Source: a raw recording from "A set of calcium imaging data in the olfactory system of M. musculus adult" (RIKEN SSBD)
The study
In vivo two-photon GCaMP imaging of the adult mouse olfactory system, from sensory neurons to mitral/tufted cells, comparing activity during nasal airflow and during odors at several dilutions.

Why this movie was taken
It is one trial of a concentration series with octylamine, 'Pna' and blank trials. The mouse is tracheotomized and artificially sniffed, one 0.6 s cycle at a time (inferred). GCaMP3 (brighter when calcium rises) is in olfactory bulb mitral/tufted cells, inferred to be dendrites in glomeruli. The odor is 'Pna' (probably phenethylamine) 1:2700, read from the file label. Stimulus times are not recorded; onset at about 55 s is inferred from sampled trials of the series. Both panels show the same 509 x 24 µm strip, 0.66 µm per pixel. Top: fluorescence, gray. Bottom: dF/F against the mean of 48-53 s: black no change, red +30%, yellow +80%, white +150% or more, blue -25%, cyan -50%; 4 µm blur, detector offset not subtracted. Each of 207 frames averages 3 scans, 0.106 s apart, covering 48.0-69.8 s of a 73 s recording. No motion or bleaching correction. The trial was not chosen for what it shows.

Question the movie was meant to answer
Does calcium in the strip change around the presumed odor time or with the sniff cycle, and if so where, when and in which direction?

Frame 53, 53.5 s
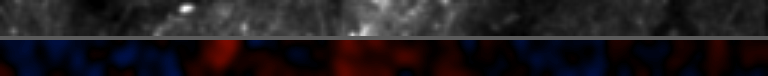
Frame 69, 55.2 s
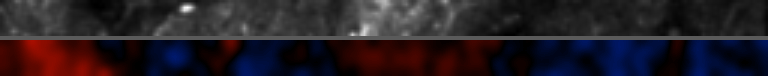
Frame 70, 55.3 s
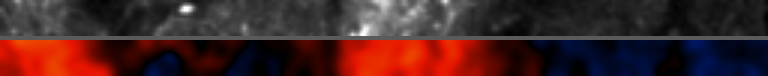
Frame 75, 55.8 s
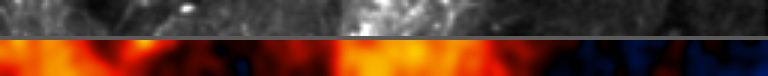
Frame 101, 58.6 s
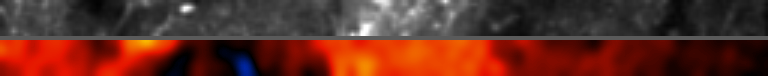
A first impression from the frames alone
A small patch has slow episodes of raised calcium that stop at odor onset and resume after odor. Frames: the patch rises from about 53.0 s, well above the sniff swings, and stays up to 54.9 s. It drops to its mean by 55.1 s, one frame before the strip end starts its odor rise. It stays near or below its mean during odor, rises again around 62.1-62.9 s, and is raised at 65.5-67.3 s in the same oblique shape before fading by 67.8 s. Established: external tufted cells can burst intrinsically. Inference: this may be one cell or dendrite with slow spontaneous activity that odor-recruited inhibition turns off. The drop at odor onset may be coincidence, since only one onset is seen, and a process moving in and out of focus would look similar.

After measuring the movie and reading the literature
One tiny bulb strip brightens slowly between odors
In five of five recordings of one place in one mouse's olfactory bulb, including one without odor, a strip about 7 micrometres wide brightens by roughly a third for one to three seconds every few seconds; the proposed odor switch-off was seen once, and the fading began before the odor response did.

The claim that odor switches this structure off fails its one available timing test. The band's decline begins at 54.65 s (54.5-54.75), while the first detectable odor rise is at 55.21 s. Its slope is that of a spontaneous ending elsewhere. The needed test, more Pna trials with an episode under way at onset, could not be run.

What is solid is the episodes themselves. A slanted band about 7 µm wide in the olfactory bulb brightens, stays bright for one to three seconds and fades, while tissue 7-11 µm to one side mostly keeps its level. This happens in 5 of 5 movies, 12 times outside odor, including 3 times in the blank, which also has 2 smaller events in the odor window. All come from one field in one mouse. Placed on 33 other positions, the same measure finds nothing as large in four movies; in octylamine 1:300, 3 positions match it. The rounded structure beside the band rises less, so it is not the main source.

Processing is an unlikely cause. The strip moves by about 0.1 pixel, the estimator detects added shifts, and even 4 pixels would fake under 8%. Averaging three scans removes nearly all of an aliased heartbeat. Focus changes cannot be measured in one plane.

The cause is inferred. Spontaneous calcium in a neuronal process is the best reading, about 75%. A vessel changing width remains possible: the band is up to 10% dimmer than its flank between episodes, and the sniff-swing test was too noisy to exclude it. Glia cannot be excluded. External tufted identity is unsupported; their intrinsic rhythm is described as theta, much faster than this.

Some inhibition by Pna is still possible, about 30%. The band has no episode through odor in the single trial, an 8 s gap against 2.6-5.9 s in the blank, and a spot 17 µm away dims by 24%. But a gap this long is only modestly unusual (p 0.02-0.13), and the band's raw level in Pna stays 7% above baseline.

The source paper was not found and the record does not mention this. The nearest paper opened reports mitral cells bursting independently in anesthetized rats, over 100 s; accessory bulb dendrites show infra-slow calcium. What is left as new is a seconds-long version in one band of one mouse: a small new case of known spontaneous activity.

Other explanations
1. Coincidence of episode end and odor onset. For: decline starts 0.5 s early, ordinary slope; an episode end within a given 0.6 s window has about 10% chance per trial, 42% over five. Against: silence through Pna. About 70% for the onset drop.

2. Vessel calibre change or blood absorption. For: oblique band, slow rhythm; the trough band is up to about 10% dimmer than the right flank. Against: episodes raise it well above the flank. The sniff-swing ratio, 1.09 ± 0.15 where 1.31 is predicted by scaling, has 12 values from 0.46 to 2.12 and does not exclude it. About 10%.

3. Movement in and out of focus. For: one plane, z not measurable; weak dy correlation -0.41. Against: the flank hardly changes in 11 of 12 episodes. About 5%.

4. Glial calcium, or sensory-axon calcium if GCaMP3 is there too. For: seconds-long events. Against: record says mitral/tufted, inferred. Not testable. About 10%.

5. Processing. Sideways motion is too small. Three-scan averaging would pass only 1-6% of a heartbeat aliased to 0.1-0.5 Hz, and signal is raised in raw gray, so the dF/F baseline did not create it. Smoothing and 2 µm raw pixels limit the width estimate. Under 2%.

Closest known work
- PMC4254087 (passages opened), nearest: mitral cells in anesthetized rats burst spontaneously, asynchronously between neighbours; cells inhibited by an odor show it only while active. Same: one element turning on and off alone. Differs: bursts over 100 s not 1-3 s, spikes not calcium, rat. Left as new: the seconds-long time scale in one glomerular-layer band of one mouse.
- PMC7244196 (passages opened): infra-slow calcium in apical dendrites of accessory bulb mitral cells, analysed at 0.01-0.3 Hz. Same: slow idle dendritic calcium. Differs: accessory bulb, glomerulus-wide ensembles.
- PMC6597857 (passages opened): artificial inhalation imaging; cites earlier work in which about a third of mitral/tufted cells are odor-suppressed; detection depends on baseline activity that can fluctuate within a trial. Differs: slow fluctuations not analysed in the passages read.
- PMC3578271 (passages opened): odor-inhibited juxtaglomerular cells; no spontaneous transients in glomerular neuropil except with deep breaths. Contrasts with these episodes.
- PMC3610170, PMC13116878 (passages opened): no slow single-process episodes in the passages read.
- PMC3166066, PMC8982644 (not opened): spontaneous bulb activity and mitral bursting.

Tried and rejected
- Cross-movie map similarity (r 0.89-0.97): inflated because every map was seeded with the same mask, which itself came from the first episode. Not used as proof; control bands and raw difference maps replace it.
- Control bands: band exceeds all 33 in 4 of 5 movies; 3 of 33 match it in octylamine 1:300.
- Whole-strip slow-variance map: patch only at the 58th-93rd percentile; stronger sites elsewhere.
- Patch 'excess' during octylamine: partly the rounded spot (2.09 vs 1.46 band, 1.59 flank in 1:8100), so not band activation.
- In octylamine movies patch correlates with dx at 0.40-0.60; odor changes both brightness and the estimate, so cause is unclear. Shift size is too small to fake the signal.
- Regular-oscillator test: inconclusive.
- Additive versus multiplicative test: noisy.
- Not possible: full 73 s, other Pna trials, z-motion.

